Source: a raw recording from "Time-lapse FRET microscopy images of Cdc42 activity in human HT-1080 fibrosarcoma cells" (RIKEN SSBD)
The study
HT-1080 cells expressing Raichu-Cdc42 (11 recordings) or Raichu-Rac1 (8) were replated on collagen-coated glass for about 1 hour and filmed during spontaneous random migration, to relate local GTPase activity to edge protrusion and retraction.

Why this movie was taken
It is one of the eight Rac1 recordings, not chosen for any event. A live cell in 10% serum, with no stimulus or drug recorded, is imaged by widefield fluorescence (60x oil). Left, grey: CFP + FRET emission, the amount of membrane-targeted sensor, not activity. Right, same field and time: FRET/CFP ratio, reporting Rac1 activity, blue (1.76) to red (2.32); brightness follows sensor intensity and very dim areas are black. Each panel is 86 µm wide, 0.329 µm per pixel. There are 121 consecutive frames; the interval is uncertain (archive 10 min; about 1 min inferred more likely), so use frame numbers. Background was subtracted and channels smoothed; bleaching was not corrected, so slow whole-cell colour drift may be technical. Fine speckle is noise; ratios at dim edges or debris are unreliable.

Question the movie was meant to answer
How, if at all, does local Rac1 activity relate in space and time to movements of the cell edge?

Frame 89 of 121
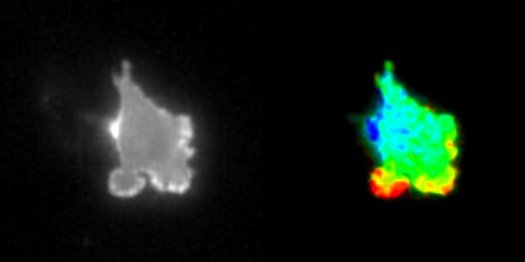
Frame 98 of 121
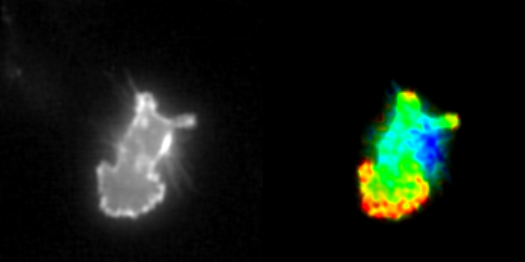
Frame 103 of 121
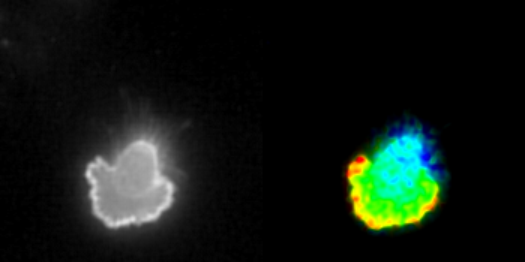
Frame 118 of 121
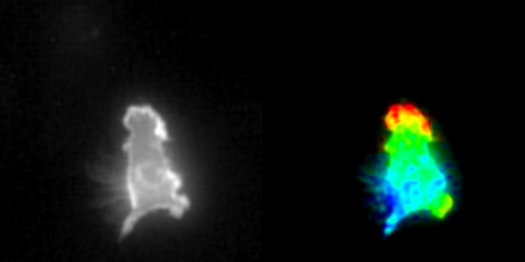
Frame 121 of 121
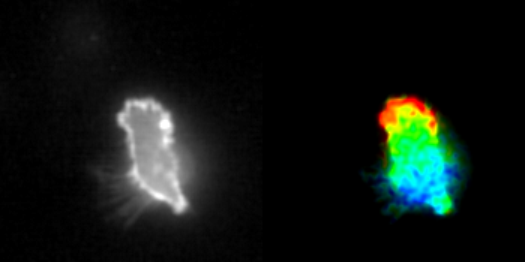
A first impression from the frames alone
The final front regrows along the path of the rear arm that collapsed, back to about the same endpoint. Frames: an anchored rear bulb sits at one place over frames 95-100 and collapses about 13 µm by frame 103, leaving a fan of strands. The new front then starts at the apex of that fan. By frame 121 its cap lies within roughly 2 µm, judged by eye, of where the old bulb had been. Inference: retraction fibres, or adhesive and membrane remnants, may template the next Rac1-active protrusion, giving the cell an external memory of its rear. From other work, retraction fibres keep integrins and can guide respreading. Alternatively, the long axis of the cell and chance could give the same line.

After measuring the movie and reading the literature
New front regrows where a tail collapsed
A crawling cancer cell pulled in its tail and later pushed its last front back over almost the same ground, but in the four cells measured such returns were no more common than chance, so this looks like one striking case and not a general memory.

The test that would show guidance, cutting the strands or imaging their adhesions, cannot be run on this movie. The test that could be run, whether cells refill vacated ground more than chance, came out against it.

The event itself is real, once, in one cell. The rear tip stayed nearly still, then fell 13-15 µm between frames 99 and 106. A fan of faint strands remained, two groups of them fixed through frame 111. A lobe grew from the apex, became Rac1-high by the ratio panel, and by frame 121 lay within 2.3-3.3 µm of the old tip and under 1 µm sideways. Of the ground lost in frames 99-103, 76% was refilled; the patch turned to 33 other angles refilled about 15% and never more than 61%.

The wording needs trimming. The front was still advancing when the film stopped. The return came late: ten frames after collapse only 11% was refilled, unremarkable among rotations. The second tail was refilled much less than the first.

I then measured 96 retractions deeper than 5 µm in four cells. Refill averaged 0.28, against 0.43 for rotated and 0.51 for distance-matched ground. Four of 96 ranked in the top 5%, about chance, and this event is one of them. The main cell leaned the other way without significance (17 of 28 above their rotated mean; 0.41 vs 0.34, p=0.21), and its pixel-level rates show no clear preference. Cells 06 and 05 avoided vacated ground, partly because they kept moving on, so pooled avoidance does not exclude local guidance. At least three strand fans were left largely unused, most clearly in cell06 after frame 99: strands are not sufficient. Whether they helped here is untested, since my strand detector failed its control.

Cell shape does not explain the site either. At frames 105-111 the cell was nearly round, and refill did not follow its long axis in any cell. I infer that several lobes competed, an upper-left one redder at first, and the tethered apex won; what decided it is unknown. Widefield blur could hide thin remaining membrane but not create a movement of this size; picking the event afterwards is the larger hazard.

The source-paper passages read say nothing of this. The idea is established: cells attracted to their own footprints (PMC8257581), daughter cells respreading along retraction fibres (PMC7614879). What is left is one example, and I score it low.

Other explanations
(1) Strands or adhesive remnants guided this regrowth (about 20%). For: 0/33 rotations match; apex sits on persistent fixed strands. Against: at least three other fans were left largely unused within 18 frames: main frames 38-42 (refill 0.11), main 56-60 (0.05), cell06 from frame 99 (0.00, strands still visible). The deciding test, removing or imaging strand adhesions, cannot be run here; my automatic strand score failed its positive control. (2) Incomplete detachment: a pointed, tethered apex simply re-spread; possible, and not separable from (1). (3) Long cell axis, the first reader's alternative: tested and weakened. At frames 105-111 the cell was nearly round (aspect 1.04-1.10), its nominal axis 60-90 degrees from the old tip, and refill did not follow axis alignment in any cell (rho -0.08 to 0.08 at 18 frames). (4) Artefact (under 5%): the result holds at thresholds 50-95 and strands are stationary. Widefield projection and channel smoothing could blur the edge and hide thin remaining membrane, but not make a 12-15 µm collapse and an 8-12 µm return; choosing the event after the fact, and stopping at frame 121, could make it look more exact than it is.

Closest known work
Nearest: PMC8257581 (d'Alessandro 2021, opened): MDCK cells on fibronectin lines and 2D patterns deposit footprints, polarise back toward visited ground and oscillate. Same: return over own path, with an active Rac1/Cdc42 reporter. Differs: many cells, conditioned-substrate test, epithelial line; here one event in HT-1080 on collagen and no overall preference. PMC7614879 (Ganguli 2023, opened): daughter cells respread along mitotic retraction fibres into the mother's footprint, called memory. Same: regrowth along fibres. Differs: mitosis, not a migrating rear. PMC4167701 (Hu 2014, opened): lamellipodia advance along filopodial integrin adhesions and pause at their ends; differs in being filopodia of spreading fibroblasts. PMC7380942 (abstract only): Rac1/Rho waves coordinating leading and trailing edges, a route without external memory. Left as new: only a single Rac1-sensor example in a migrating cell.

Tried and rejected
Automatic strand detection as a predictor of later protrusion: both versions failed their positive control (frame 105 fan mostly missed; second version called 48% of sectors positive in cell06). Their results, mostly no effect and one negative (cell08, 15 frames: 0.051 vs 0.355), are not used. Long-axis bias as the cause, which my first draft favoured: dropped, as the cell was nearly round when the lobe started. Rac1_cell05 was analysed only for frames 1-60 because the cell then leaves the field. The 25+ frame bins in a check rest on few episodes and are not interpreted. Shorter horizon (10 frames) removes the event's excess.

